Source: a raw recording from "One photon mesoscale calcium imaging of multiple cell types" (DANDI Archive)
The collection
One-photon widefield imaging of the dorsal cortex of mice with GCaMP6 in excitatory neurons (imaged awake and anaesthetised) or in PV, SOM or VIP inhibitory interneurons (imaged awake), so that cortex-wide activity can be compared across brain states and cell types.
This recording: one of many, not chosen for what it shows. Awake mouse SLC13, GCaMP6 in excitatory neurons; no stimulus or behaviour is recorded. Both hemispheres are seen from above, nose up; the picture may be mirrored. Left: raw fluorescence at 470 nm excitation, vessels dark. Right: 470 nm dF/F minus 395 nm (largely calcium-insensitive) dF/F, each against the pixel's median in this clip, from -1.5% (black) to +5.6% (white); brighter means more calcium. Signals are pooled; single cells are not resolved. Each wavelength was taken at 10 Hz; 3 raw frames are averaged per movie frame (about 0.3 s), giving 200 frames, 0 to 59.7 s. The right panel is smoothed, with dim and saturated pixels damped; motion and bleaching are not corrected. Vessel-shaped changes and flicker outside the brain are residual blood or movement signals. Scale is not reliably recorded.

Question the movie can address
Does pooled excitatory calcium activity change across the dorsal cortex of an awake mouse over a minute and, if so, where, when and how similarly in the two hemispheres?

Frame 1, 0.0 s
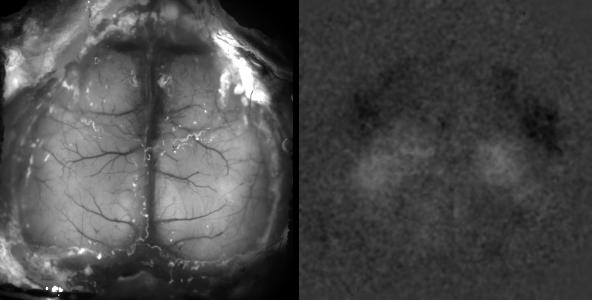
The system is the awake mouse's dorsal cortex: two hemispheres either side of the midline sinus, with motor areas toward the nose, somatosensory areas in the middle and laterally, retrosplenial cortex beside the midline and visual areas at the back. When excitatory neurons fire, calcium enters through voltage-gated channels and binds GCaMP6, raising its fluorescence. Each pixel pools many cell bodies, dendrites and axons, weighted toward superficial layers. Elsewhere, callosal connections and shared thalamic and neuromodulatory drive often make matching areas rise together, especially around movement or arousal. With no stimulus given, this recording probes that ongoing activity; subtracting the 395 nm signal should remove much, though not all, of the blood contribution.

At this moment the cortex is near its median level but not uniform. Excitatory populations in mid-cortex of both hemispheres, probably limb or medial whisker somatosensory cortex, are modestly elevated in roughly matching positions. Anterolateral cortex, probably orofacial sensorimotor, lies below its median on both sides, more deeply in one hemisphere. Posterior, presumably visual, and retrosplenial cortex sit close to baseline. The thin branching streak within one elevated patch is probably residual vessel signal. One frame cannot show whether this paired activity is rising or fading.

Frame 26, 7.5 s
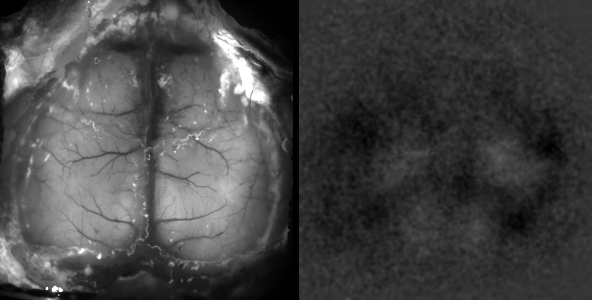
The cortex stays in a low-amplitude, shifting pattern of ongoing activity, with brief paired events but no sustained rise. The mid-cortical somatosensory populations keep returning above their median on both sides, usually weaker in one hemisphere. This suggests shared drive with some independence between the hemispheres.

Around them, activity changes within about a second. Frontal and lateral populations rise together on both sides at 1.8 s, and anterolateral cortex again at 3.3 s. Near 2.4 s, small lateral patches, probably whisker or orofacial somatosensory cortex, are briefly elevated in both hemispheres and are gone by 3.6 s. At 4.2 s the somatosensory populations peak at 1.1–1.5% with a weak posterior rise. Small facial or limb movements could do this, but no behaviour was recorded.

Retrosplenial and medial posterior cortex dip repeatedly, most clearly near 5.1 s while somatosensory cortex stays raised, and recover only for single 0.3 s steps at 6.3 and 6.9 s. The dips are present in the 470 nm signal itself, so reduced excitatory firing is plausible, although blood signal beside the sinus could contribute.

Now anterolateral cortex is low on both sides again and posteromedial cortex is slightly raised, with a deeper posterolateral dip in one hemisphere.

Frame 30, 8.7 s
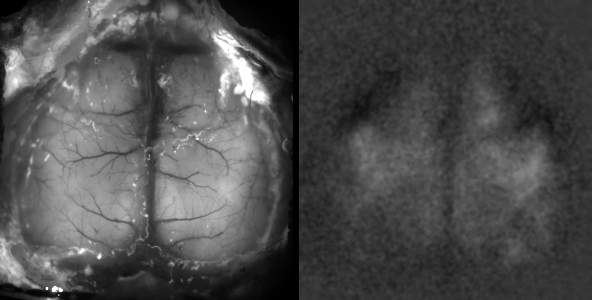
The excitatory network now recruits much more of the dorsal cortex, in a sequence lasting about a second. The paired somatosensory populations rise first, by 7.8 s, while anterolateral cortex dips to its lowest on both sides, about 1.4% below its median. Activity then extends laterally, probably into whisker or orofacial somatosensory cortex. By 8.7 s, medial frontal and posterior cortex have also risen modestly, and the earlier posterolateral dips have disappeared. The midline sinus stays dark between the hemispheres, as expected if the rise comes mainly from neural tissue.

The two sides broadly match. A compact frontal patch, probably motor cortex, stands out in only one hemisphere, but in the 470 nm signal alone both frontal sides rise about equally, so this asymmetry depends on the blood correction and need not be one-sided firing. Somatosensory-to-motor projections, callosal links and a shared arousal or movement signal could all contribute; order alone cannot separate them. The anterolateral dip is shrinking but persists, and could be reduced firing or imperfectly subtracted blood signal.

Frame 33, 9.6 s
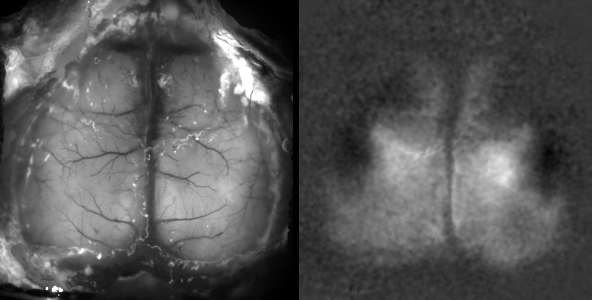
The excitatory network now produces the largest cortex-wide event so far, but not by building steadily on the 8.7 s rise. That earlier activity partly fades first: at 9.0–9.3 s frontal and posterior cortex are near baseline or only faintly raised, while both somatosensory populations keep about 1% of signal. Then, within one 0.3 s step, somatosensory, retrosplenial, posterior (presumably visual) and medial frontal populations rise together on both sides. One somatosensory focus is the strongest point after correction, at about 4%, but the 470 nm signal alone jumps almost equally on the two sides, by about 3%, so the asymmetry need not mark a more excitable side.

Such near-simultaneous onset suggests shared thalamic, callosal or arousal-related drive, perhaps with movement. It is carried mainly by the 470 nm signal, with little change in the 395 nm reference over somatosensory cortex, so it is not a blood-flow effect. The thin rim beside the sinus brightens at both wavelengths and probably includes less blood absorption there.

Lateral cortex, probably whisker or orofacial, goes the opposite way. Elevated at 8.7 s, it is below its median on both sides by 9.3 s and stays low. Withdrawn input or local inhibition could explain this, as could residual blood signal.

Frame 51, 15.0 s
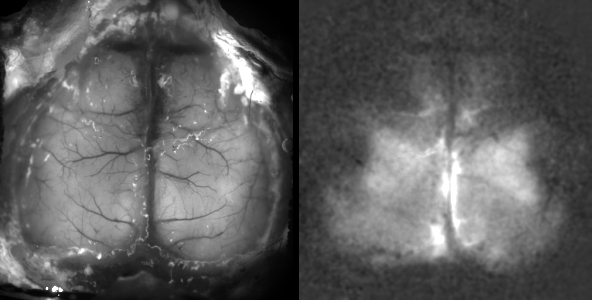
The excitatory network stays engaged for more than five seconds instead of returning to baseline, but its regions fluctuate separately. The 9.6 s event peaks at 9.9 s and weakens by 10.5 s, then somatosensory populations strengthen again on both sides as oblique bands by 11.4 s. Posterior, presumably visual, cortex follows its own course: raised by 13.2 s, weaker at 14.1 s while somatosensory and medial frontal cortex remain active, then raised again at 15.0 s. This argues against one uniform brightness artifact and suggests shared arousal- or movement-related drive acting on partly independent areas.

Blood follows the neurons. From about 10 s the 395 nm reference falls over both somatosensory areas, reaching 2.6 and 5.5% below its median by 12.3 s, as expected if active cortex receives more absorbing blood. The 470 nm signal there is then at or below its own median, so the height of the sustained plateau rests on the correction; the fast changes are safer evidence of firing.

Flicker outside the brain appears near 11.7 s and peaks near 14.4 s, so the mouse probably moved. The intense strips flanking the sinus are strongest at 15.0 s, when that flicker has stopped. Both edges brighten at both wavelengths, which a sideways shift would not do; less blood absorption beside the sinus is likelier than retrosplenial firing alone. The lateral dips of 9.6 s vanish, return briefly on one side near 12 s, and are gone by 15.0 s.

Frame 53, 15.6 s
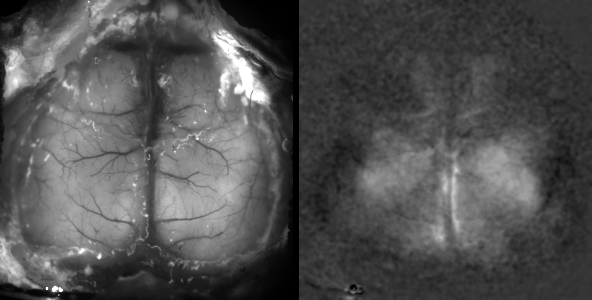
The excitatory network partly disengages, and the loss is regional. Over 0.6 s, posterior, presumably visual, cortex falls from over 2% to about 0.7% above its median on both sides, with its lateral part in one hemisphere dropping first. The paired somatosensory populations weaken too but stay the most active, again as oblique bands. Medial frontal cortex keeps a faint paired elevation, while lateral cortex beside the bands dips slightly below its median on both sides.

Firing has probably dropped across most of the network, with the fluorescence falling as calcium is cleared and leaves GCaMP6. The posterior loss is almost entirely in the 470 nm signal, with the reference nearly unchanged, which supports this reading. Somatosensory cortex may retain more input, may simply have started higher, or may be held up by the large blood correction there.

The midline strips also fade sharply, at both wavelengths. Flicker outside the brain returns from 15.3 s, so the mouse may be moving, but the strips are weakening as it returns; a quick change in blood filling beside the sinus explains them better than sideways displacement.

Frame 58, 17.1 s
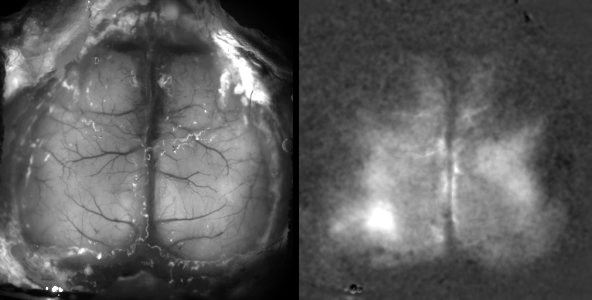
A strong, local excitatory event breaks out in posterolateral cortex of one hemisphere, probably visual cortex. The population there is only modestly raised at 16.8 s, about 1.2%, then 0.3 s later exceeds the display range, with a weaker extension laterally that might include higher visual areas. The matching region opposite rises only to about 2%, so the cause is not simply a shared arousal signal. Input from the opposite eye or a local spontaneous burst could explain it; no visual stimulus was recorded. The jump, a little over 4%, is in the 470 nm signal itself and is as one-sided there, without a rise in the reference, so calcium is much likelier than blood flow.

The network's disengagement was brief. Somatosensory populations stay active throughout, weaker on the side of the new focus at 16.2–16.5 s; that side then partly recovers and spreads as medial frontal cortex, near baseline at 16.2–16.5 s, rises again on both sides.

The midline strips flare at 15.9 s and collapse by 16.2 s along with vessel branches. They change at both wavelengths with almost no lateral shift of the brain, which points to blood filling of the sinus margin and veins.

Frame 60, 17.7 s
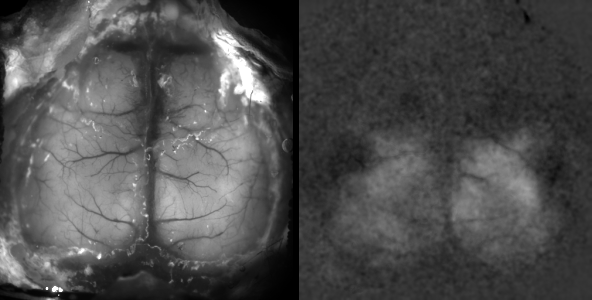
The focal burst ends almost as abruptly as it began, and the excitatory network contracts to its somatosensory and posterior areas. By 17.4 s the posterolateral, presumably visual, population has fallen from beyond the display range to about 3%, and by 17.7 s it nearly merges with its surroundings. A brief synchronous volley followed by calcium clearance could do this: the excess halves in roughly 0.2–0.3 s, within the range of fast GCaMP6f lines and quicker than GCaMP6s (mean half-decays of about 0.14 s in one GCaMP6f line and 0.36–0.51 s in GCaMP6s lines [PMC4177405]); the variant here is not stated. The fall is in the 470 nm signal, and flicker outside the brain is lower during the burst than just before it, so movement is an unlikely source.

Medial frontal populations disengage over the same 0.6 s, reaching their median on both sides, probably as motor or arousal-related drive wanes. Somatosensory and posterior populations stay raised bilaterally. Retrosplenial and posteromedial cortex look stronger opposite the former focus, but that difference comes from the reference rather than the 470 nm signal, so it may be uneven blood volume. Small lateral dips reappear on both sides. The midline strips fade, while dark vessel lines remain within the active region, showing that blood correction is incomplete.

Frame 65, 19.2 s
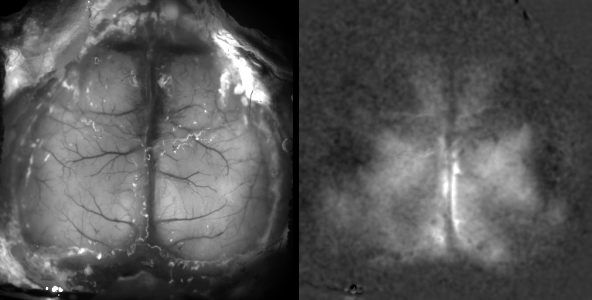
The excitatory network re-engages most strongly along the midline, then broadens again. At 18.0 s activity is still confined mainly to the somatosensory bands and posteromedial-to-posterior cortex. At 18.3 s retrosplenial and medial posterior populations rise to over 2% on both sides, and in the same 0.3 s step medial frontal cortex climbs from its median to about 0.7%, strengthening further by 18.6 s. Somatosensory cortex stays active throughout, whereas more lateral posterior, presumably visual, cortex sinks to under 1% at 18.6–18.9 s and partly recovers by 19.2 s, when the somatosensory populations also strengthen and the two hemispheres match better than at 17.7 s.

Renewed movement or arousal drive, reaching frontal and retrosplenial cortex before visual cortex recovers, is a plausible cause. The broad wedges at 18.3 s extend beyond the sinus edge, so some retrosplenial firing is likely. The sharper strips that follow, peaking near 18.9 s, light up along vessel branches on both sides of the sinus while the brain hardly shifts, so changing blood absorption probably dominates there. Lateral cortex dips slightly again on both sides, with the same ambiguity as before.

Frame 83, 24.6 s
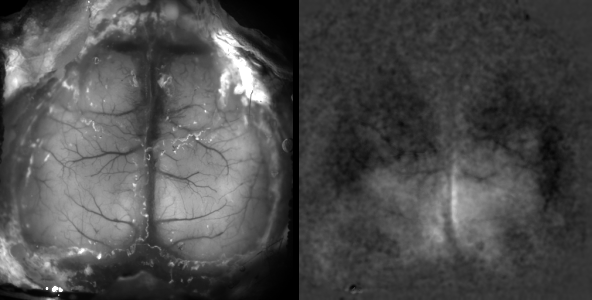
The excitatory network holds its re-engaged state for more than four seconds, then loses its anterior half. From 19.2 to 23.7 s, somatosensory and posterior populations stay raised on both sides, while medial frontal cortex weakens at 20.1 s and returns by 20.4 s, as flicker outside the brain reaches its strongest and suggests movement. A compact posterior, presumably visual, focus stands out in one hemisphere from 19.5 to 21.9 s and blends into its surroundings by 22.8 s. At its 19.8 s peak the 470 nm signal is equally high opposite, so much of its one-sidedness comes from the reference and, unlike the 17.1 s burst, it is weak evidence of one-sided firing.

Between 24.0 and 24.6 s, medial frontal cortex falls to its median and the somatosensory bands from about 2.5 to under 1%, their anterior parts and lateral cortex going below their medians. Retrosplenial and medial parietal-visual cortex remain elevated, whereas lateral posterior cortex sinks toward baseline. Loss of movement-related or arousal drive could quiet sensorimotor populations first. The 395 nm reference over somatosensory cortex also falls, to 5–6% below its median, so a large blood-volume rise accompanies the dip and its exact depth is uncertain.

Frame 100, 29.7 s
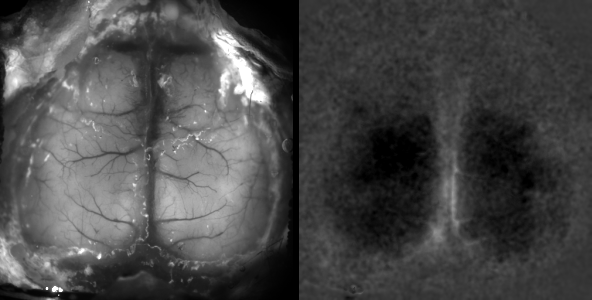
The excitatory network runs down to its quietest state so far, with interruptions. Around 25.5 s, flicker outside the brain and branching vessel streaks indicate movement, and posterior activity breaks up. A somatosensory band persists to 26.7 s in one hemisphere, when retrosplenial and posteromedial populations also flash up on both sides by about 1.5% for a single 0.3 s step. By 27.0 s most cortex is near its median, with faint bilateral frontal elevation, so the 24.6 s sensorimotor dip did not lead directly to lasting silence.

Retrosplenial populations rise again on both sides, peaking near 28.5 s at about 2%, while somatosensory cortex sinks. This paired wedge extends beyond the sinus without obvious flicker outside the brain, favouring neural activity over displacement. By 29.7 s it has narrowed to a midline strip, while somatosensory and more posterior, parietal-visual cortex fall well below their medians bilaterally.

Withdrawal of movement- or arousal-related drive probably lowers firing across these areas. At 27.0–27.9 s the dip in one hemisphere was centred along a vessel and the reference was still 1.5–2.5% low, so blood signal mattered then. By 29.7 s the reference is within about 0.5% of its median in the somatosensory core, so this low is mainly a fall in GCaMP6 fluorescence.

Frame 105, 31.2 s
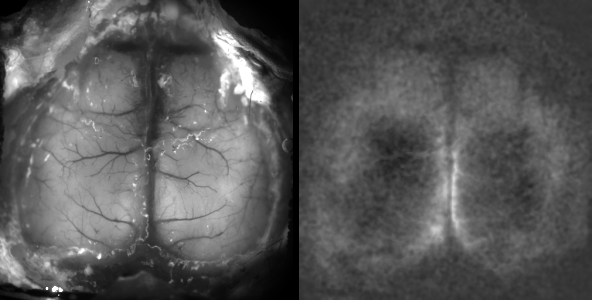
The excitatory network stays in its quiet state for about another second, then begins to recover from its margins inward. Somatosensory and parietal-visual populations remain well below their medians on both sides through 30.6 s, easing only briefly at 30.0 s. From 30.9 s, frontal, lateral and far posterior populations rise together in both hemispheres, and by 31.2 s they form a modestly active surround. The somatosensory core climbs from more than 1% below to about its median, but is still the lowest part, more so in one hemisphere.

This reverses the 7.8 s order, when somatosensory cortex led. Renewed arousal or motor-related drive may be reaching frontal and lateral cortex first, while the core still lacks input or is inhibited. A lingering blood-volume excess is unlikely to hold the core down, because its 395 nm reference has already returned to its median by 30.6 s. By 31.2 s, however, the reference has risen 1–3% across the cortex along with the 470 nm signal, as if blood volume were falling everywhere, so the size of the recovery is uncertain. Retrosplenial cortex stays elevated, with a broader flank at 30.6 s, but the sharp strip beside the sinus brightens at both wavelengths and remains ambiguous.

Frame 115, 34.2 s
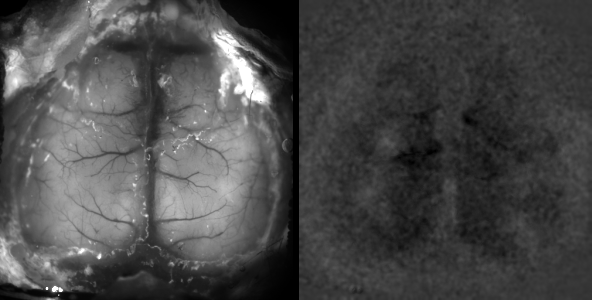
The excitatory network's recovery peaks and then falls away in steps. At 31.5–31.8 s the somatosensory core is briefly about 0.4% above its median, and compact lateral populations, probably whisker or orofacial somatosensory cortex, rise by up to 2% in both hemispheres. Their balance shifts: one side is slightly stronger at 32.1 s and the other at 32.7 s. They weaken by 33.0 s, return with frontal cortex at 33.3 s, and are lost by 33.6 s. Whisking or facial movement could provide shared input with side-to-side differences, but neither was recorded. The core sinks again from 32.1 s, so the inward recovery was not sustained.

Retrosplenial and posterior populations then rise on both sides at 33.9 s, before a single 0.3 s step drops much of the cortex below its median by 34.2 s, consistent with withdrawn drive. The midline strips collapse in the same step as a bright vessel branch turns dark. The 470 nm signal and the reference fall together there, without measurable sideways movement, so a rapid blood change contributes and makes the final dip's depth uncertain.

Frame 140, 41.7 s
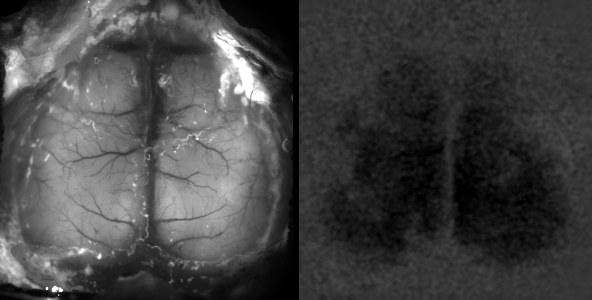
The excitatory network moves into its broadest low state so far, through interrupted dips rather than one steady decline. A first low at 34.5 s takes the somatosensory core about 1% below its median. Retrosplenial and posteromedial populations rise faintly on both sides at 35.4 s while the core stays low, but this is gone by 36.6 s. Paired somatosensory-parietal dips deepen by 37.8 s and ease by 39.3 s, so bleaching alone cannot explain them.

At 40.5 s, a posterolateral, presumably visual or association, population is briefly elevated in one hemisphere while anterolateral cortex dips on both sides, more deeply in that same hemisphere. By 41.7 s, somatosensory, parietal-visual, retrosplenial and much of frontal cortex lie well below their medians bilaterally. The somatosensory core was deeper at 29.7 s; what is new is the spread.

This probably reflects withdrawal of shared arousal or movement-related drive, with reduced rather than absent firing. The fall is mostly in the 470 nm signal, with the 395 nm reference within about 0.6% of its median, so blood adds little beyond the persistent dark vessel. The midline sinus falls less than the tissue, so its relative brightness is not evidence of retrosplenial firing.

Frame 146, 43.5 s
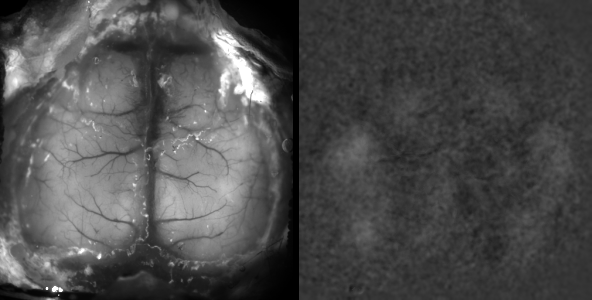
The excitatory network climbs out of its broad low state from its lateral margins, in steps. At 42.0 s the low has eased only slightly, with no region clearly leading. Lateral populations, probably whisker or orofacial somatosensory cortex, then rise above their medians, first in one hemisphere at 42.3 s and on both sides by 42.6 s, when anterolateral frontal cortex joins faintly. The medial somatosensory-parietal core partly recovers at 42.9 s, sinks again on both sides at 43.2 s, and returns to about its median by 43.5 s. Lateral cortex is now raised bilaterally, with the stronger focus opposite the side that led, plus a posterolateral patch in that hemisphere and faint paired frontal activity.

This resembles the margin-first order of 31.2 s, with lateral cortex ahead, consistent with orofacial or arousal-related drive reaching it first. The core's alternation could be rhythmic shared input, but it is at the limit of 0.3 s sampling, so aliased breathing or pulse cannot be excluded. The persistent dark vessel still shows local residual blood signal.

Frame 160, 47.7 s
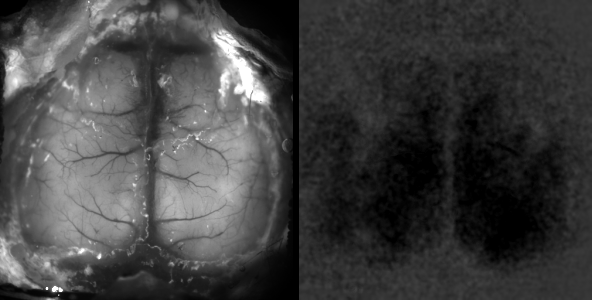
The excitatory network does not hold its 43.5 s recovery. It swings between broad lows and brief regional rebounds, ending in the deepest cortex-wide low so far. Posteromedial populations sink first, by 44.1 s, while lateral somatosensory foci persist. By 45.0 s the low includes lateral cortex on both sides.

At 45.6 s frontal and posterolateral, presumably visual, populations rebound bilaterally, the visual focus stronger in one hemisphere, while lateral somatosensory cortex opposite it stays low. By 46.2 s lateral cortex is raised on both sides, more strongly opposite the visual focus, which has faded. Regions therefore recover at different times rather than through one shared gain change.

After a last partial recovery at 47.1 s, most of the cortex drops together by 47.7 s, to about 1% below its median on average and deepest posteriorly in one hemisphere, where it reaches the bottom of the display range. The 470 nm signal falls while the reference stays near its median over most of the cortex, so this is mainly less calcium rather than more blood. These swings resemble the slow, synchronised fluctuations known from quiet wakefulness, probably reflecting intermittent loss of shared drive. Dark vessels show that some residual blood signal remains.

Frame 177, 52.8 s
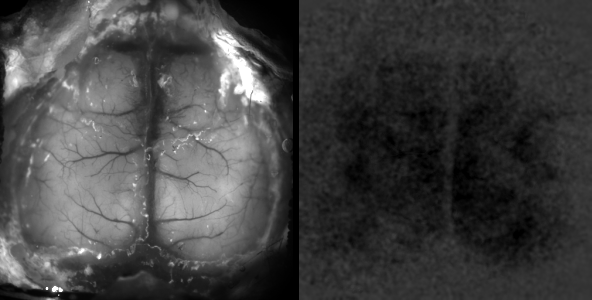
The excitatory network leaves its low from the lateral margins again, but the rebound fades into another deep low without recruiting the whole cortex. From 48.3 s, lateral populations, probably whisker or orofacial somatosensory cortex, rise on both sides while posterior cortex lags, most in the hemisphere that dipped deepest. By 49.5 s these foci weaken and faint paired posterolateral patches, presumably visual, appear. At 50.1 s a pair of posteromedial patches lights up beside the midline, and at 50.4 s anterolateral cortex falls bilaterally, so activity shifts backward as it wanes.

At 51.9 s a compact population in one hemisphere, probably posterior whisker cortex or its border with visual-association cortex, rises about 1% above its median without a matching focus opposite; it is gone 0.3 s later. Its smooth, non-vascular shape, its presence in the 470 nm signal and the absence of flicker outside the brain favour a local burst, perhaps from one-sided whisker input, over movement.

At 52.2 s the whole cortex drops together, as deeply as at 47.7 s, most of all laterally opposite that focus, and it is only easing by 52.8 s. This broad bilateral low again lies in the 470 nm signal, consistent with weak shared drive.

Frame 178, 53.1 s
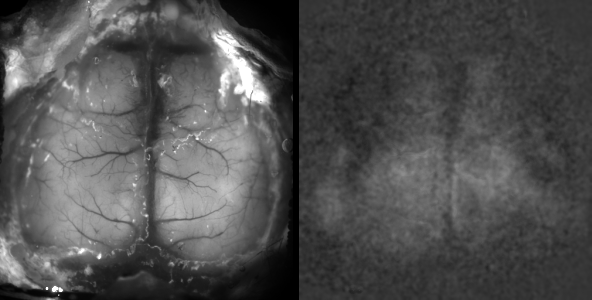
The excitatory network leaves its low abruptly, and this time from the core rather than the margins. Within one 0.3 s step, somatosensory-parietal, medial posterior and, more faintly, medial frontal populations go from below their medians to above them on both sides. The strongest rise, over 2%, fills mid-cortex, the area that lagged in the recoveries at 31.2, 43.5 and 48.6 s, while anterolateral cortex only returns to its median. A weaker posterolateral patch, perhaps visual-association cortex, joins in one hemisphere, whereas far posterior cortex opposite, among the deepest areas at 52.8 s, barely passes its median.

The near-simultaneous onset resembles 9.6 s and suggests a shared thalamic or arousal-related volley, perhaps with limb or body movement. The rise covers tissue while the sinus stays darker, and it is almost wholly in the 470 nm signal with the reference nearly flat and no flicker outside the brain, which strongly favours neural calcium. Vessel branches and a one-sided strip beside the sinus brighten too, so a little local blood signal remains. One frame cannot show whether the activity will last.

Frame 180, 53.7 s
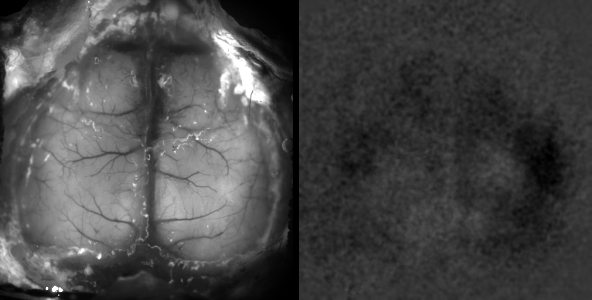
The mid-cortical volley peaks and collapses within 0.6 s, so the excitatory network is only briefly recruited. At 53.4 s somatosensory-parietal populations hold or strengthen slightly on both sides, to nearly 2%, and the posterolateral patch gains a weaker partner opposite, while medial frontal cortex is already returning toward its median. By 53.7 s the core is barely elevated, with faint remnants in posteromedial cortex and in one somatosensory area, and frontal cortex lies below its median bilaterally.

The sinus-edge strip fades and bright vessel branches turn dark at 53.4 s, just as the tissue signal peaks. The brain does not measurably shift then, so these lines are more likely local blood changes than displacement. The tissue signal itself rises and falls in the 470 nm signal while the reference changes by under 0.6%. A short shared volley followed by calcium clearance is therefore plausible; so quick a fall would suit GCaMP6f better than GCaMP6s, but the variant is not stated.

Lateral, probably whisker or orofacial, cortex dips on both sides at the peak. The dip then deepens in one hemisphere as the core fades, so it does not simply mirror core activity. It too is in the 470 nm signal, leaving withdrawn input or local inhibition as likelier causes than blood.

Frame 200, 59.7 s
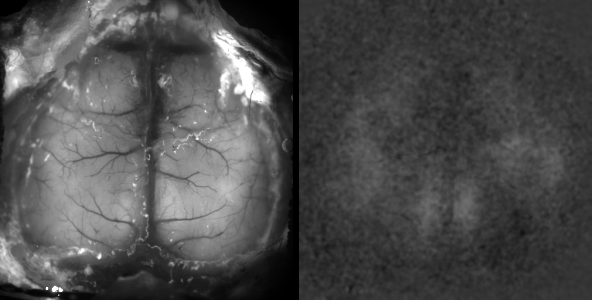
The excitatory network falls into another broad bilateral low by 54.6 s, then alternates between regional rebounds and lows, ending modestly active. At 55.5 s a strong paired band of anterolateral cortex, probably orofacial sensorimotor, rises about 1.7% and reverses to more than 1% below its median by 56.1 s, much the largest swing there and one the 470 nm signal shows too. Between these, at 55.8 s, lateral and posteromedial populations are raised on both sides. By 56.7 s posteromedial cortex has sunk again, while oblique somatosensory bands stay active, stronger in one hemisphere, so the regions are not following one shared gain.

At 57.6 s the low returns, deepest beside the midline, and spreads at 57.9 s. Anterolateral cortex leads a recovery at 58.5–58.8 s that fails at 59.1 s, leads again at 59.4 s, and by 59.7 s lateral somatosensory and paired retrosplenial-posteromedial populations are raised. Fluctuating arousal, orofacial or other movement-related drive is a plausible cause. The retrosplenial patches extend beyond the darker sinus, favouring some neural activity, but the reference also falls about 1% beside the sinus at 57.6 s, so blood signal probably shapes that swing.

Across the minute, the hemispheres broadly match, with local asymmetries; the sustained activity of 9.6–24 s does not return.

